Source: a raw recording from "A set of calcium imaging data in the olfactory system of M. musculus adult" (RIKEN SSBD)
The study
The depositors used in vivo two-photon GCaMP imaging in adult mice to record sensory neurons, their axon terminals in olfactory bulb glomeruli, and mitral/tufted cells, comparing activity during nasal airflow (natural breathing, artificial sniffing or continuous flow) and during odors at several dilutions.

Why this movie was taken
It is one trial of a benzaldehyde/valeraldehyde series under periodic or continuous airflow. Here: benzaldehyde 1:100, continuous airflow (both inferred from file labels); the odor itself may be pulsed. Filmed: mitral/tufted cells, probably dendrites in glomeruli (inferred); GCaMP variant and mouse genotype not given. Both panels show the same 509 x 24 µm strip (0.66 µm per pixel). Top: fluorescence, gray, lightly smoothed. Bottom: dF/F against the 47-52 s mean, 4 µm blur: black no change, red +30%, yellow +80%, white +150% or more, blue -25%, cyan -50%. 207 frames, 0.106 s apart, each the mean of 3 scans, covering 47.0-68.8 s of a 76 s recording. Stimulus times are not recorded; odor onset at about 54 s is inferred from other signals in the series. No motion or bleaching correction; detector offset not subtracted, so dF/F sizes are approximate.

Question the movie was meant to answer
Does mitral/tufted cell calcium change around odor delivery under continuous airflow, and if so where, when and in which direction?

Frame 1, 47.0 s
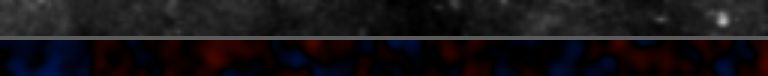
Mitral and tufted cells are the output neurons of the olfactory bulb, and this strip probably crosses their apical dendritic tufts in several glomeruli. Each glomerulus collects axons from sensory neurons expressing one odorant receptor; their glutamate excites the tufts, while periglomerular and granule cells restrain the output cells through GABA. GCaMP reports the calcium that enters with depolarization and spiking, so it follows firing only indirectly and with a lag, and a fall is visible only if the cells were already active. Breathing normally delivers odor in pulses, and sensory neurons can also respond to airflow pressure. Continuous flow should weaken that rhythm, so the trial asks whether benzaldehyde alone excites or suppresses these cells, and in which glomeruli.

At present the cells appear to be at rest or in ongoing baseline activity, about 7 s before the inferred odor onset. Diffuse fluorescence fits a dense neuropil of fine dendrites, and one compact bright spot could be a small cell body or a thick process cut across. Calcium deviates only weakly, in scattered patches of both signs; a broader patch at one end of the strip sits slightly low. Such patches could be spontaneous activity or photon noise, and one frame cannot separate them.

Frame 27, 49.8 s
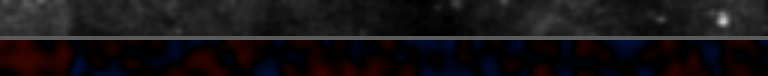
The output-cell dendrites at one end of the strip share spontaneous, pre-odor calcium fluctuations, while elsewhere small deviations flicker without a lasting pattern. Calcium in the end patch is slightly low at 47.0 s, rises about 8% at 47.2 s and 5% at 48.5 s, falls to about 12% below its mean at 49.0-49.1 s, then swings back to 7% above by 49.3 s and is still mildly up at 49.8 s. The whole patch moves together and the stronger rise stops close to the edge of the brighter neuropil, as expected if it belongs to one glomerulus, whose mitral and tufted tufts share sensory input and are coupled electrically and by glutamate spillover. This spatial coherence makes pure photon noise less likely there than the first note allowed.

The swings are irregular so far, which suits intrinsic bursting of external tufted cells or variable leftover input better than a steady airflow rhythm; slight tissue movement in depth could mimic them, though the neighbouring neuropil does not share them. With odor still about 4 s away by inference, this sets the background that any odor response must exceed.

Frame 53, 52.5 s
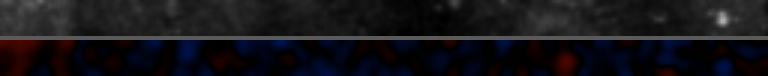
The output-cell dendrites in the end glomerulus go through further spontaneous calcium swings, still before the inferred odor onset. Calcium is about 7-8% up at 50.3-50.4 s, falls to 12% below its mean at 50.9 s and stays low until 51.6 s, then rises briefly to 7% above at 51.9 s, dips again and is slightly up at 52.5 s. The swings again stop near the edge of the brighter neuropil, and the adjoining neuropil does not share them, which strengthens the case for tufts of one glomerulus firing together. The short rises fit bursts, perhaps driven by external tufted cells. The low phases are probably GCaMP decay between bursts, because the reference mean includes the high phases; they need not mean active inhibition.

The intervals are uneven, roughly 1-2 s between larger swings, and show no steady breathing-like beat. Tissue movement in depth remains possible but would have to be confined to this glomerulus. Elsewhere the small patches do not persist, including an isolated one at 52.5 s, and the bright compact structure holds steady, so no other response is established.

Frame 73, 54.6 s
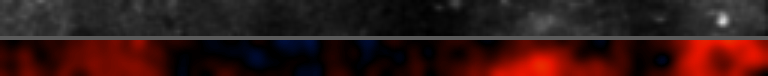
The output-cell dendrites in at least two glomerular regions now become excited, probably by benzaldehyde. Calcium shows no sustained rise through 54.5 s, then by 54.6 s climbs roughly 20-30%, slightly more in places, in the diffuse neuropil patch and around the compact bright structure farther along. A weaker rise, about 15%, covers the neuropil beside the end glomerulus, while the middle stays near baseline with no clear suppression. Sensory axons carrying benzaldehyde-responsive receptors probably release glutamate onto these tufts, recruiting regions to different degrees. The timing fits the inferred onset; tissue movement is less likely because the structures stay in place. The compact structure itself shows a smaller relative rise, perhaps because resting fluorescence is high or it belongs to a less responsive cell.

The end glomerulus dips about 7% at 52.7-52.8 s and recovers within 0.3 s, one more irregular spontaneous swing. Before the odor it follows no regular beat at the rate of breathing or of artificial sniffing, so continuous airflow alone does not pace it. Its mild rise at 54.6 s, about 6%, remains within that range.

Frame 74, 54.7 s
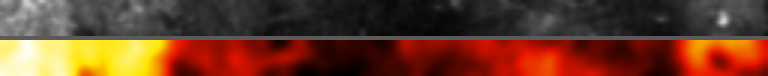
The output-cell dendrites of the end glomerulus and its neighbouring neuropil now fire in a strong, nearly synchronous burst. Within about 0.1 s, calcium goes from near baseline to roughly 120-150% above it in the end glomerulus, and from a mild rise to about 80-100% in the adjoining zone. The steps between zones and the sharp outer border suggest two neighbouring glomeruli, or subregions of one, with separate sensory input. Synchrony on this timescale probably reflects convergent sensory glutamate amplified by external tufted bursts and dendritic coupling.

Recruitment is staggered: the diffuse patch and the area around the compact structure rose first. The patch now climbs a little further, to about 30-40%, while the latter reaches about 40%, with parts at 50-60%. Different receptor sensitivities could set these latencies. The middle rises weakly, by real excitation or scattered light, without suppression. The slower-starting end glomerulus already responds most strongly.

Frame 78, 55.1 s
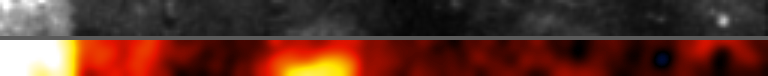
Glomerular regions now separate by timing as well as strength, so the output-cell tufts respond in a sequence rather than as one block. In the end glomerulus, calcium passes the +150% display limit at 54.8 s, appears brightest near 54.9 s and is starting to fall by 55.1 s. The adjoining zone drops from about 80-100% to 30%, which supports two glomeruli with a sharp border between them. The diffuse patch and the neuropil around the compact structure also fade.

Meanwhile, a middle region near baseline at 54.7 s climbs to about 80-90% by 55.0 s and holds. Its late, local rise means the middle contains a responding glomerulus, correcting my suggestion of weak excitation or scattered light.

Receptor affinity, or inhibition delaying spikes, could set this order; glutamate input itself reaches different glomeruli at different latencies after one inhalation of the same odor [PMC8059884]. The brief early responses probably reflect a burst curtailed by periglomerular GABA, or falling sensory drive as a pulse of odor passes if delivery is pulsed. One small spot dips below baseline in a single frame, too little to establish suppression.

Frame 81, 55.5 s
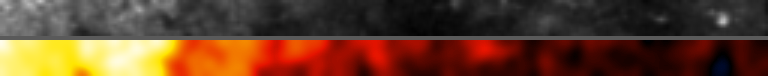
The output-cell tufts begin a second burst about 0.7 s after the first, in a different spatial pattern. Calcium in the end glomerulus falls from above 150% to roughly 50-60% by 55.4 s, while the adjoining zone, down to about 20%, jumps to 75% and then above 100% by 55.5 s. Because one rises while the other is still falling, they are probably separate glomeruli; the end glomerulus then recovers to about 100%. A third zone beyond them climbs from near baseline to about 50%, whereas the middle glomerulus fades to 20-30% and the area around the compact structure stays near baseline.

Renewed firing argues against simple exhaustion of sensory drive. A second pulse of odor, residual breathing input or inhibition-paced bursting of external tufted cells could reset the tufts; one interval cannot tell which. The adjoining zone's stronger second peak may reflect growing odor drive or waning inhibition. The end glomerulus loses most of its calcium signal within 0.4 s, which needs a fast GCaMP and an almost complete stop in firing; the other structures do not shift with it, so tissue movement is not required. Brief, small dips still do not establish suppression.

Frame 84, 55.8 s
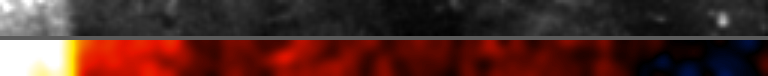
The second burst now ends in the same order as the first: the adjoining and third zones peak and collapse, while the end glomerulus peaks slightly later and fades last. Its calcium jumps from about 100% to beyond the +150% display limit by 55.6 s and stays there through 55.7 s, with only slight fading by 55.8 s. The adjoining zone, which peaked near 120% at 55.5 s, falls to about 30%. The third zone and several middle patches peak at 55.6 s, at roughly 60%, then drop to about 10-20%. This repeated offset across a sharp border strengthens the case for separate glomeruli. The end tufts probably receive later, stronger or longer sensory drive, while elsewhere the input ends or periglomerular GABA cuts the burst short; lateral inhibition from the active glomerulus is possible but not shown.

Around the compact structure the early excitation is gone. The structure itself sits about 4% below baseline by 55.8 s and the nearby neuropil only about 1%, close to noise, so suppression is not established there.

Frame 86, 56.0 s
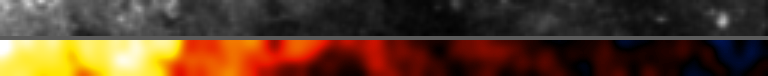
The output cells of the adjoining zone fire a third burst, about 0.6 s after the second, so their drop by 55.8 s was a trough between bursts. Their calcium stays near 30-40% through 55.9 s, then jumps to about 110% by 56.0 s. The third zone rises with it, from about 20% to 45%, as it did at 55.5 s. The end glomerulus first falls from beyond +150% to about 100%, then holds there, as it did at the start of the second burst.

The two inner zones therefore share a rhythm, and the end glomerulus probably follows it with a delay. A repeated input, such as pulsed odor or residual breathing, could pace all three, with receptor affinity or periglomerular inhibition setting each phase; alternating lateral inhibition is also possible. The sharp edge between the adjoining and third zones makes a uniform tissue shift an unlikely explanation.

Around the compact structure calcium lies within about 1% of baseline on average and the structure itself a few percent below, still too little to establish suppression.

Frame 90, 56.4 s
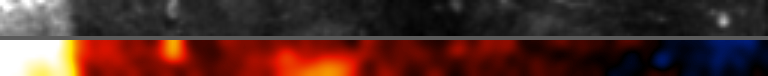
The output cells complete a third shared burst, led by the adjoining zone and held longest by the end glomerulus. Calcium in the end glomerulus jumps from about 100% to beyond the +150% display limit by 56.1 s and only begins to fade at 56.4 s. As at 55.5-55.6 s, its course trails the adjoining zone by about 0.1 s, so it shares the rhythm with a lag and a longer discharge. The third zone peaks near 80% at 56.1 s, then falls with the adjoining zone to roughly 15-20%. A thick process at their border stays higher, perhaps because it clears calcium slowly.

A middle patch rises to about 50% at 56.3 s as its neighbours fade, suggesting a late-phase glomerulus, as in the first burst. Common paced input fits better than alternating lateral inhibition. Intervals near 0.6 s match the period of the artificial sniff used elsewhere in this series, and no such beat preceded the odor, so pulsed odor delivery is a better guess than residual breathing.

Around the compact structure calcium is now about 3-5% low, and 7% low on the structure itself, a first hint of weak suppression, though loss of tonic drive would look the same.

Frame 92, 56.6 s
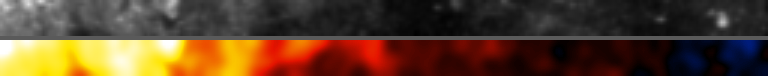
The output cells of the adjoining and third zones fire a fourth shared burst, about 0.6 s after the third, so benzaldehyde is still driving a repeating response rather than one transient. Calcium in the adjoining zone climbs from about 20% at 56.4 s to 50% at 56.5 s and above 100% by 56.6 s, while the third zone reaches about 60%. The thick process at their border rises with them, to about 120%, so it probably belongs to a responding cell rather than merely clearing calcium slowly.

The end glomerulus drops from beyond +150% to about 100% as this burst starts, then holds, repeating its earlier lag. The late middle patch fades from about 50% to 15%. This recurring order, at about 1.6-1.7 Hz, favours shared pacing with glomerulus-specific phase. In a repeat trial of the same stimulus these bursts fall at the same clock times to within about 0.02 s, which breathing would not do by chance; pulsed delivery of the odor is the likely pacemaker.

Calcium around the compact structure stays about 3-6% low without following the burst cycle, so it neither joins the paced response nor moves with it.

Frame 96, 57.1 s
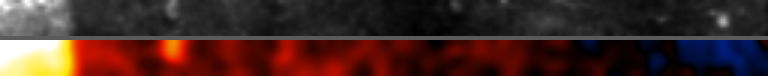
The output cells complete the fourth burst in the same order as before, which strengthens the case for one shared pacemaker, probably pulsed odor delivery. The adjoining zone holds above 100% as the third zone and end glomerulus catch up at 56.7 s, the end glomerulus jumping from about 100% past the +150% display limit. The inner zones then collapse to roughly 10-20% by 57.1 s, while the end glomerulus stays at or above the limit through 56.9 s and only then begins to fade. The third zone's peak, about 90%, is its highest yet after 30%, 60% and 77%, so this glomerulus is recruited pulse by pulse; stronger sensory drive or weakening inhibition could explain it.

The thick process stays near 50% after its surroundings fall, so it probably both fires with the burst and clears calcium more slowly. Small middle patches and thin processes brighten at 56.7-56.8 s and fade, fitting a few dendrites recruited by the burst.

Around the compact structure calcium stays about 4-5% low, 5-8% on the structure itself, again compatible with weak suppression or lost tonic drive.

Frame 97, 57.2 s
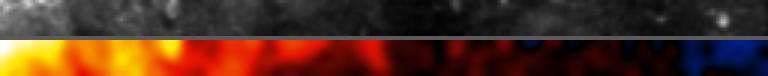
The output cells of the adjoining zone start a fifth burst, about 0.6 s after the fourth, so the paced benzaldehyde response continues. Their calcium jumps from roughly 17% to 60% in about 0.1 s. The third zone joins more weakly, at about 30%, and the thick process between them climbs from about 50% to 70%, again firing with the burst.

The end glomerulus falls from about 125% to 85% on average, repeating the lag seen at 56.6 s. Its late discharge is probably ending just as the next input reaches its neighbours. The fall is steep but needs only a fast GCaMP and nearly silent tufts; the compact structure and thick process keep their positions, so movement is not needed to explain it.

A narrow middle strip rises to about 35%, possibly a recruited dendrite, while tissue beyond it fades. Near the compact structure calcium remains about 5-8% low, unaffected by the burst, still consistent with weak suppression or lost tonic drive.

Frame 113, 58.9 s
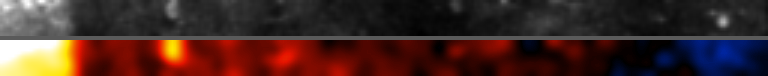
The output cells keep bursting with the shared rhythm, every 0.6 s, nearly 5 s after the inferred odor onset, so benzaldehyde drive shows little overall adaptation. The end glomerulus exceeds the +150% limit near 57.4, 58.0 and 58.6 s. Between bursts it falls only to about 80-95%, so incomplete GCaMP decay probably fills its troughs.

The adjoining and third zones instead fall to roughly 15-20% between bursts. The adjoining zone peaks at a steady 106-112%, while the third zone grows from about 85% to over 100%, catching up burst by burst. Matched peaks do not make them one glomerulus: in a valeraldehyde trial of this series the adjoining zone alone responds, as a discrete patch ending near the thick process, while the third zone hardly does, so they probably receive different receptor inputs. The thick process reaches about 140% at each peak, then retains 60-70%.

Middle patches and thin processes brighten at every peak and fade at every trough, while fixed structures show no matching sway, so rhythmic firing explains them better than focus shifts. Calcium around the compact structure sinks slowly through all phases, to about 8% low and 12% on the structure itself, supporting weak sustained suppression or lost tonic drive.

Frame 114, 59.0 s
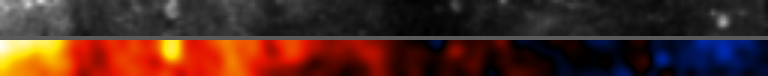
The output cells of the adjoining and third zones begin another burst, on schedule about 0.4 s after the 58.5 s peak, so the paced drive persists some 5 s after the inferred odor onset. Within about 0.1 s calcium climbs from 13% to about 30% in the adjoining zone and from 16% to 40% in the third zone. Their near-simultaneous start fits one pulsed input reaching two glomeruli of similar latency. The thick process rises with them, from just under 70% to 85%, so it fires again while still carrying calcium from the last burst.

The end glomerulus falls as its neighbours rise, from about 120% to 75% on average, repeating its lagged phase. Farther along, middle patches slip from slightly raised to near or just below baseline, so their trough also comes late. Phase-shifted sensory input could explain both falls.

Around the compact structure calcium stays about 8% low, a little more on the structure itself, still consistent with weak sustained suppression or lost tonic drive.

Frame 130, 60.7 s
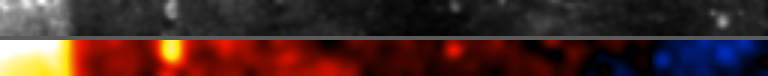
The output cells complete three more shared bursts, peaking in the adjoining zone near 59.1, 59.7 and 60.3 s, so benzaldehyde still drives them about 6.5 s after the inferred onset, with no overall adaptation. The adjoining zone reaches about 100%, 110% and 113% and the third zone about 100%, 97% and 111%, both falling to roughly 10-25% each time, including now. Recruitment of the third zone has therefore levelled off, and it now matches its neighbour.

The end glomerulus passes the +150% limit in every burst, about 0.1 s later than its neighbours, and keeps roughly 70-90% in the troughs before each new burst.

Thin processes in the middle appear at each peak and vanish between. Falls above 80 percentage points within 0.3 s mean the tufts nearly stop firing between pulses and the GCaMP is fast; fixed structures do not sway or dim with the beat, so movement need not be invoked. The beat keeps its 0.6 s period to within a frame, as expected of externally pulsed odor. Around the compact structure, calcium stays about 7-8% low in every phase, 10-15% on the structure itself, which fits sustained suppression or lost tonic drive.

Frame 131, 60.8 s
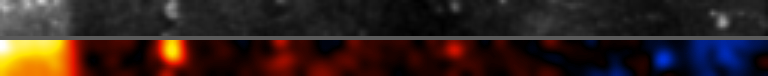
The output cells of the adjoining and third zones sink into the deepest trough since the bursts became regular, with no new burst yet about 0.4 s after the 60.3 s peak. Their calcium drops from about 17% to 4% in both zones, and one small patch dips just below baseline. The thick process between them falls more gently, from about 90% to 70%, fitting slower clearance in that cell.

The end glomerulus also falls, from about 120% to 75%, this time while its neighbours are quiet. A neighbour's burst therefore need not trigger this fall, which further weakens the lateral-inhibition explanation; its own late discharge probably ends as the paced sensory input wanes. One deep trough cannot tell a slightly delayed cycle from the start of odor withdrawal, because the next burst is only just due.

Around the compact structure, calcium stays about 8% low, 12% on the structure itself, consistent with sustained suppression or lost tonic drive.

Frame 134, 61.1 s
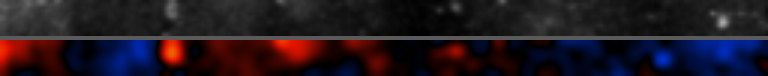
The output cells miss a beat: 0.7 s after the 60.3 s peak no new burst has come, so the paced drive has paused or ended, probably because odor delivery stopped. Calcium in the end glomerulus falls steadily from about 75% to 40%, then 23%, then 10%, with a time constant near 0.2 s, probably GCaMP decay with little firing left. Its high troughs therefore depended on bursts renewing calcium every cycle.

The adjoining zone sinks to about 8% below baseline, its first clear undershoot. Inhibition or afterhyperpolarization could silence its spontaneous firing, or the resting input itself may be gone. The thick process drops only from about 70% to 37%, with no burst to refill it, which favours slow clearance over continued firing.

A middle patch rises slightly, from about 12% to 23%, perhaps a late-phase glomerulus or rebound from inhibition, though this could be brief fluctuation.

Around the compact structure calcium stays about 8% low, so its dip outlasts the neighbours' bursts so far; slow drift remains possible.

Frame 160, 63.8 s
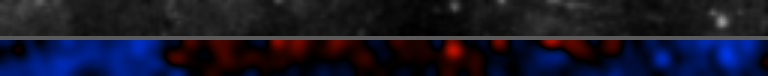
The output cells have stopped their paced bursting, most likely because odor delivery ended near 60.5-61 s, so the missed beat was the end of the response. Calcium in the end glomerulus drops below baseline by 61.3-61.5 s and, with the adjoining zone, stays roughly 5-14% low through 63.8 s with no 0.6 s beat. Post-odor granule or periglomerular inhibition, afterhyperpolarization or lost spontaneous firing could explain this quiet; the same undershoot recurs in a repeat trial, so it is a reproducible response rather than chance drift.

The undershoot stops sharply at the thick process, beyond which the third zone stays slightly raised, about 4% at first and 5-10% at 62.8-63.5 s. Opposite after-effects on the two sides again argue for separate glomeruli. The thick process itself decays to below 10% over about 1.5 s, as slow calcium clearance predicts.

Around the compact structure calcium remains about 9% low, 12-16% on the structure itself, nearly 3 s later. It was flat before odor and sank mainly during the odor, which bleaching does not explain, but a slow tissue shift of about 0.3 µm developed over the same seconds, so focus may contribute.

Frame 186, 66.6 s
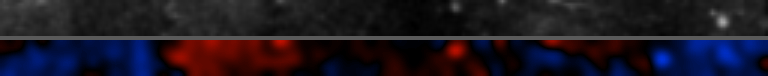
The output-cell tufts of the third zone carry more calcium after the odor response, while those of the adjoining zone are still below rest but recovering. Calcium in the third zone climbs to about 13% by 64.2 s and 15% at 64.8 s, dips to 9% at 65.2 s, returns to 15% at 65.6 s and is 11% up at 66.6 s. These changes show no 0.6 s beat. Rebound from inhibition, an odor-off response or raised tonic input could explain the rise, which also occurs in a repeat trial.

The rise stops sharply at the thick process, beyond which the adjoining zone recovers steadily from about 12% to 6-7% low, as expected if its resting firing is returning. The end glomerulus is mostly low, but brief rises to or just above baseline, as at 64.6 s, suggest that its spontaneous firing is resuming.

The compact structure remains about 15% low and its surroundings 9%, while a middle spot stays about 15% up. Small fixed spots like these are sensitive to a slight position change. The broader neuropil decrease is harder to dismiss: it recurs with benzaldehyde, whereas a valeraldehyde trial excites this area and leaves it near baseline.

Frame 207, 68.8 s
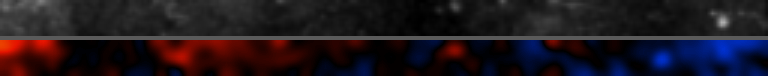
The output-cell tufts of the end glomerulus resume firing in brief, separate episodes about 6-8 s after the odor response ended. Their calcium rises to about 13% above baseline at 67.0 s and is mostly low again by 67.3-67.7 s. It rises to about 10% at 68.5 s and again to 12% on average at 68.8 s, with parts well above that, stopping at the glomerulus's border. These irregular episodes resemble the pre-odor swings in pace and are only slightly larger, so spontaneous bursts of external tufted cells or variable resting input could drive them; nothing shows the 0.6 s beat.

The adjoining zone returns from about 6% low to baseline by 68.0 s, so bleaching cannot explain its undershoot; inhibition, afterhyperpolarization or lost resting input probably wore off. The third zone stays about 5-12% up, which may be raised tonic firing, with drift still possible. The compact structure remains about 14% low and its surroundings 9%, unchanged since 62 s.

Overall, this trial shows strong, paced, glomerulus-specific excitation, a weaker post-odor undershoot, and near the compact structure a slow decrease during odor that is probably weak suppression but partly confounded by a small tissue shift.

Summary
Mitral and tufted cells collect sensory glutamate through dendritic tufts in glomeruli, while periglomerular and granule cells restrain them. GCaMP follows their firing indirectly. Before odor, the end glomerulus (the assignment to glomeruli is inferred) shows small, irregular fluctuations of about 10% and no regular beat. At 54.6 s, near the inferred onset, calcium rises first in a diffuse neuropil patch and around the compact structure. At 54.7 s the end glomerulus and adjoining zone follow abruptly, and by 55.0 s a middle region peaks late. Ten bursts then run to 60.3 s, about 0.6 s apart. The adjoining zone peaks at about 100-120% after a first burst of 90%, while the third zone is recruited from 30% to about 100%. The end glomerulus lags by about 0.13 s, exceeds +150% and stays above about 70% between most bursts. Bursting stops by 61 s, and the end and adjoining tufts sink about 10-13% below baseline. The adjoining zone recovers by 68 s, and the end glomerulus resumes brief activity at 67.0 and 68.5-68.8 s. Receptor-specific sensory drive, paced by probable odor pulses and shaped by local inhibition, probably explains the sequence.

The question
The movie answers largely. Calcium clearly changes around the inferred odor period, and the secure change is excitation: onset at 54.6-54.7 s, glomerulus-specific peaks from 54.8 to 55.1 s, repeated bursts, and collapse between 60.7 and 61.5 s. It is strongest in the end glomerulus, adjoining and third zones, and weaker or briefer elsewhere. A post-odor decrease follows in the end and adjoining regions, clearest at 61.5-64 s, and recurs in a repeat trial. Around the compact structure brief excitation gives way to a slow fall, to about 8% by 60 s and 9% afterwards. It is flat before odor, recurs in the repeat and is absent after valeraldehyde, so weak benzaldehyde suppression or lost tonic drive is likely; in other mice, suppressed output-cell calcium nearly always accompanied reduced glutamate input [PMC8059884]. A tissue shift of about 0.3 µm develops alongside it and leaves that conclusion moderate. Onset is inferred from the series, offset from the collapse itself.

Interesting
First, bursting at 1.65 Hz appears under continuous airflow only with odor. It matches the 0.6 s artificial sniff of the periodic trials, and its bursts fall at the same clock times in a repeat trial, to within about 0.02 s. Pulsed odor delivery is therefore a better explanation than breathing or free-running external tufted cells. I am confident of the rhythm and fairly confident that it is external; fixed structures do not move with it. Recording the odor valve, odor concentration and respiration would settle it.

Second, the adjoining and third zones burst almost together here, yet valeraldehyde drives the adjoining zone and hardly touches the third. They are probably separate glomeruli sharing one pulsed input, and the third is recruited over five to seven pulses while the adjoining zone is steady. My confidence in the separation is high, in its cause low. Imaging glutamate release together with calcium would separate growing input from waning inhibition.

Third, the thick process joins bursts but keeps about 50-100% between them, then decays with a time constant near 0.6 s, against 0.2 s in the neuropil. It may be a large dendrite or cell that clears calcium slowly; I am moderately sure. Simultaneous electrical recording would separate slow clearance from continued firing.

